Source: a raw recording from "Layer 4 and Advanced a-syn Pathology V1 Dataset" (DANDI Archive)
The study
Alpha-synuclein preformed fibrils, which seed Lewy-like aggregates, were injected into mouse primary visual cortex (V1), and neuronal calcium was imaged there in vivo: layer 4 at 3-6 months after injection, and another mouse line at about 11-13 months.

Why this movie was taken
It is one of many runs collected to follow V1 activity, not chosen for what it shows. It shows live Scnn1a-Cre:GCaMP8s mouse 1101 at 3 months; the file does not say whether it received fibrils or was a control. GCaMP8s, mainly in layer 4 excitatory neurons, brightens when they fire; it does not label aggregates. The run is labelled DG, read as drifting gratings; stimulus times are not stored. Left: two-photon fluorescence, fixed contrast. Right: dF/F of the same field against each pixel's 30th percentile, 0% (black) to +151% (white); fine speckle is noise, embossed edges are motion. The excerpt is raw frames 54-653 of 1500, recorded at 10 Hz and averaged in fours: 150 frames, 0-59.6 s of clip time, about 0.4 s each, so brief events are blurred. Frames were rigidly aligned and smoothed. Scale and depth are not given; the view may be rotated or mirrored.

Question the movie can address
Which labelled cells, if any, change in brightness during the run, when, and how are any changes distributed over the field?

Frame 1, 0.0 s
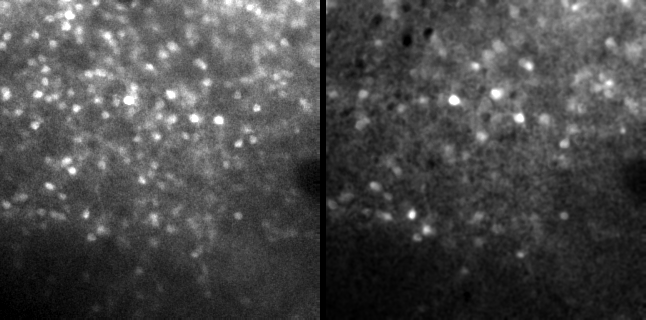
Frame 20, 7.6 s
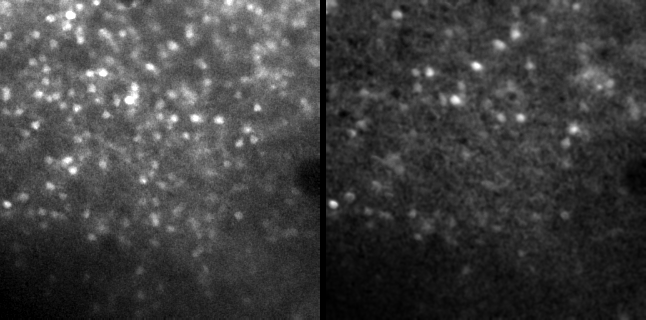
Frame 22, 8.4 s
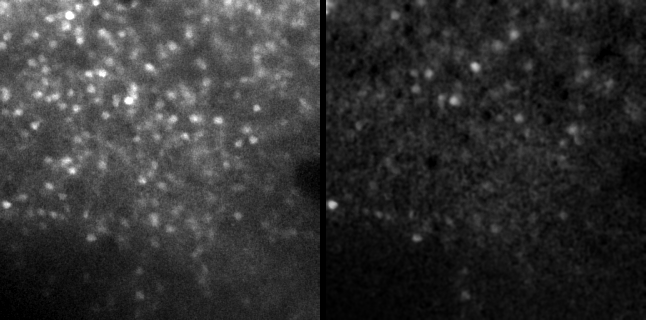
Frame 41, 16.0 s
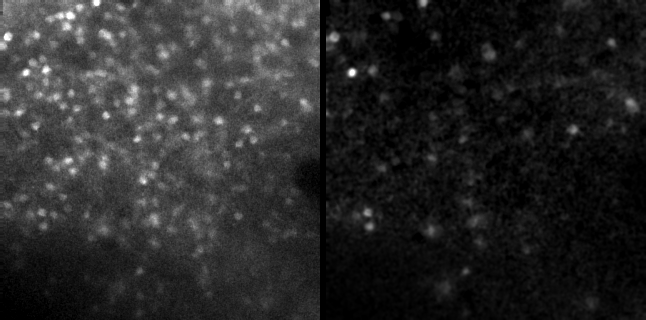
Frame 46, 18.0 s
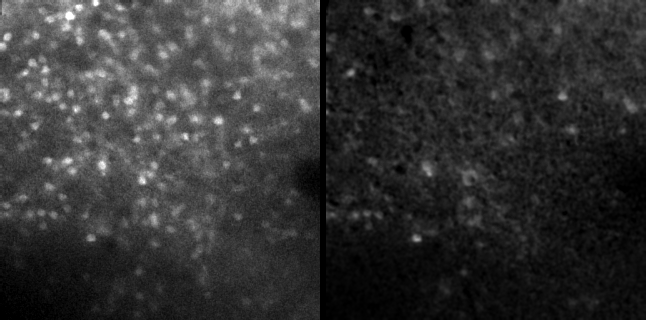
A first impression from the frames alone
The two most conspicuous silent somata of the early active state appear to be the edge neighbours that lead later. Seen: two dark dF/F spots persist from 0 s to about 10 s while surrounding neuropil is about 50% above baseline. By position they match the two edge neighbours that brighten strongly at about 19-28 s; one is bright again at 31-34 s. In raw fluorescence they are dim early and bright later. The notes describe the dark cells and the later leaders separately and never link them. Inference: cells may be left out of, or suppressed in, the early state (perhaps running or high arousal) and released afterwards. Two simpler readings remain. Frequent later activity lifts their 30th-percentile baseline and exaggerates the early darkness. A slow depth change could also have brought them into focus.

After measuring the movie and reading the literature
A quiet neuron later becomes a leader
In a movie of a mouse's visual cortex, one neuron of 231 stayed quiet for about 6 seconds while most cells around it were active and later rose more than any other, but its neighbour was already brightening early, and across the field early quiet did not generally predict later activity.

The tests that would decide the cause could not be run: there is no running, pupil or stimulus record, only one early high-activity epoch, and no comparable epoch in five other movies. What follows is description.

The reader linked two dark spots in the opening seconds to two neighbours that brighten at 19-28 s. The link holds fully for one. Soma A is the darkest of 231 regions and has the largest later rise. Its fluorescence is flat (435-466) for 6 s while its surround is about 40% above baseline, then reaches at least 772, display-clipped. The silence is in raw fluorescence and survives baselines taken from lulls. It is rest: suppression below rest appears only when much neuropil is subtracted. A is not dark to 10 s; it fires at 7-9 s and falls again in the 17 s lull, so it was in plane before the later bouts and was not simply released when the state ended.

The left spot is two somata. B, the co-leader, ramps from the first second and is far above its 17 s level early (581 versus 380). It is not silent. It nevertheless remains third-darkest against late lulls, and looks ordinary only against the 17 s lull. B2 is brighter at 0-6 s than at 19-28 s.

Is there a rule? In displayed dF/F, darker early cells are more active later (rho -0.67), but time-shifted traces give -0.32. With floor or lull baselines the relation is absent or weakly positive (+0.09 to +0.23). Against my reading: A's darkness is matched by none of its other time shifts, both top later cells fall among the three darkest in only 0.75% of shuffles, and 3 of 12 early-silent cells enter the later top ten. These tests are post hoc and ignore correlation between cells, but the baseline alone does not explain the pair.

Lateral motion was negligible. Local structure around A in the early epoch is typical of the field (0.93, median 0.95), so refocusing is unlikely, though a small early shift remains possible. Averaging cannot create the plateau; the excerpt hides how the state began.

Individual V1 cells negatively correlated with locomotion are published (PMC5289925); what is left is one cell's time course. No paper for this dataset was found. I conclude that one neuron was left out of the early activity and strongly active later, for an untested reason, beside a neighbour already rising. Low interest.

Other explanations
1. Active suppression in a running/high-arousal state, then release (about 0.12). FOR: A at rest in the highest global epoch; its correlation with the field is -0.55 at 0-18 s but +0.43 at 36-60 s; the 0.75% joint shuffle. AGAINST: below-rest F appears only with neuropil weights near or above 0.7 (early minus late lull: +37, -20, -43, -77 at weights 0, 0.5, 0.7, 1; lull SD 33), and most cells look silent-shifted at weight 1 (65 of 231). A fires at 7-9 s and is low again in the 17 s lull, so leaving the state does not simply release it. B correlates +0.51 with the field at 0-18 s. One epoch; no behaviour record.

2. Depth change (about 0.05). FOR: the 0-6 s structure correlates 0.89-0.92 with later lulls versus 0.94-0.97 among lulls; locally at A 0.93 versus 0.95 for the 17 s lull. AGAINST: activity also lowers this; A's local value is typical (median 0.95, 5-95% 0.90-0.98); sharpness unchanged (0.130 versus 0.131); A is in plane by 7-8 s and B from 0 s. A small early shift is not excluded.

3. 30th-percentile baseline alone. Exaggerates B (baseline 515-533 versus lull 380). Not sufficient for A, and not all of B's darkness: B is still third-darkest against late lulls.

4. Neighbour light. An elongated structure at (37,108) is bright early (677) and dimmer at 19-28 s (447); it raises A's early F, so cannot create the effect. A's far side reads 392 then 662.

5. Grating tuning (part of the ordinary reading). Field autocorrelation peaks near 4 and 8 s (0.29, 0.59), compatible with a stimulus cycle; untested.

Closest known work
Nearest: PMC5289925 (passages opened): mouse V1 excitatory-cell activity correlates with locomotion from -0.30 to 0.81. Same: individual cells differ in state preference, including negative. Different: running was measured; the passages read say nothing on early-silent cells becoming leaders. Left as new: only the single time course of cell A.

PMC5030095 (passages opened): V1 layer 4 and layer 2/3 locomotion responses do not differ significantly. Same area and layer; behaviour recorded there.

PMC5823956, FISSA (passages opened): neuropil contaminates somatic signals and subtraction can give negative signals. Same analysis hazard; not the percentile-baseline effect.

PMC8643497 (passages opened): increased activity and synchrony in layer 2/3 somatosensory cortex after striatal fibrils. Different area, layer and injection.

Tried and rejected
Own-maximum normalisation gave early-later rho -0.49 (shift null -0.25, 95% -0.36 to -0.14), with early-silent cells slightly more active later (median 0.28 versus 0.22, n = 27); rejected because shared scaling and the early decline bias it, but it favours the reader. Disjoint-floor rho 0.04. Split-half baseline rho 0.19, inside its null 0.10-0.36; in that analysis displayed darkness versus the rest of the clip was 0.01, not negative. Early-silent versus other cells' later activity depends on neuropil weight: 0.05 versus 0.12 (p 0.09), 0.05 versus 0.09 (p 0.11), 0.03 versus 0.05 (p 0.001) at weights 0.5, 0.7, 1; at weight 0 only A qualifies. My first claim that B's darkness is largely a baseline effect was narrowed after a check. In the earlier shuffle the darkest cell was top-two later in 5.9%.

Averaging and excerpt: averaging in fours cannot make a 6 s plateau. The excerpt starts 5.4 s into the run, so the start of the high state is unseen and every baseline comes from this minute only. Rigid alignment, single-plane axial blur and neuropil leakage could alter the depth below rest, not A's later rise. Not done: all 1500 frames.

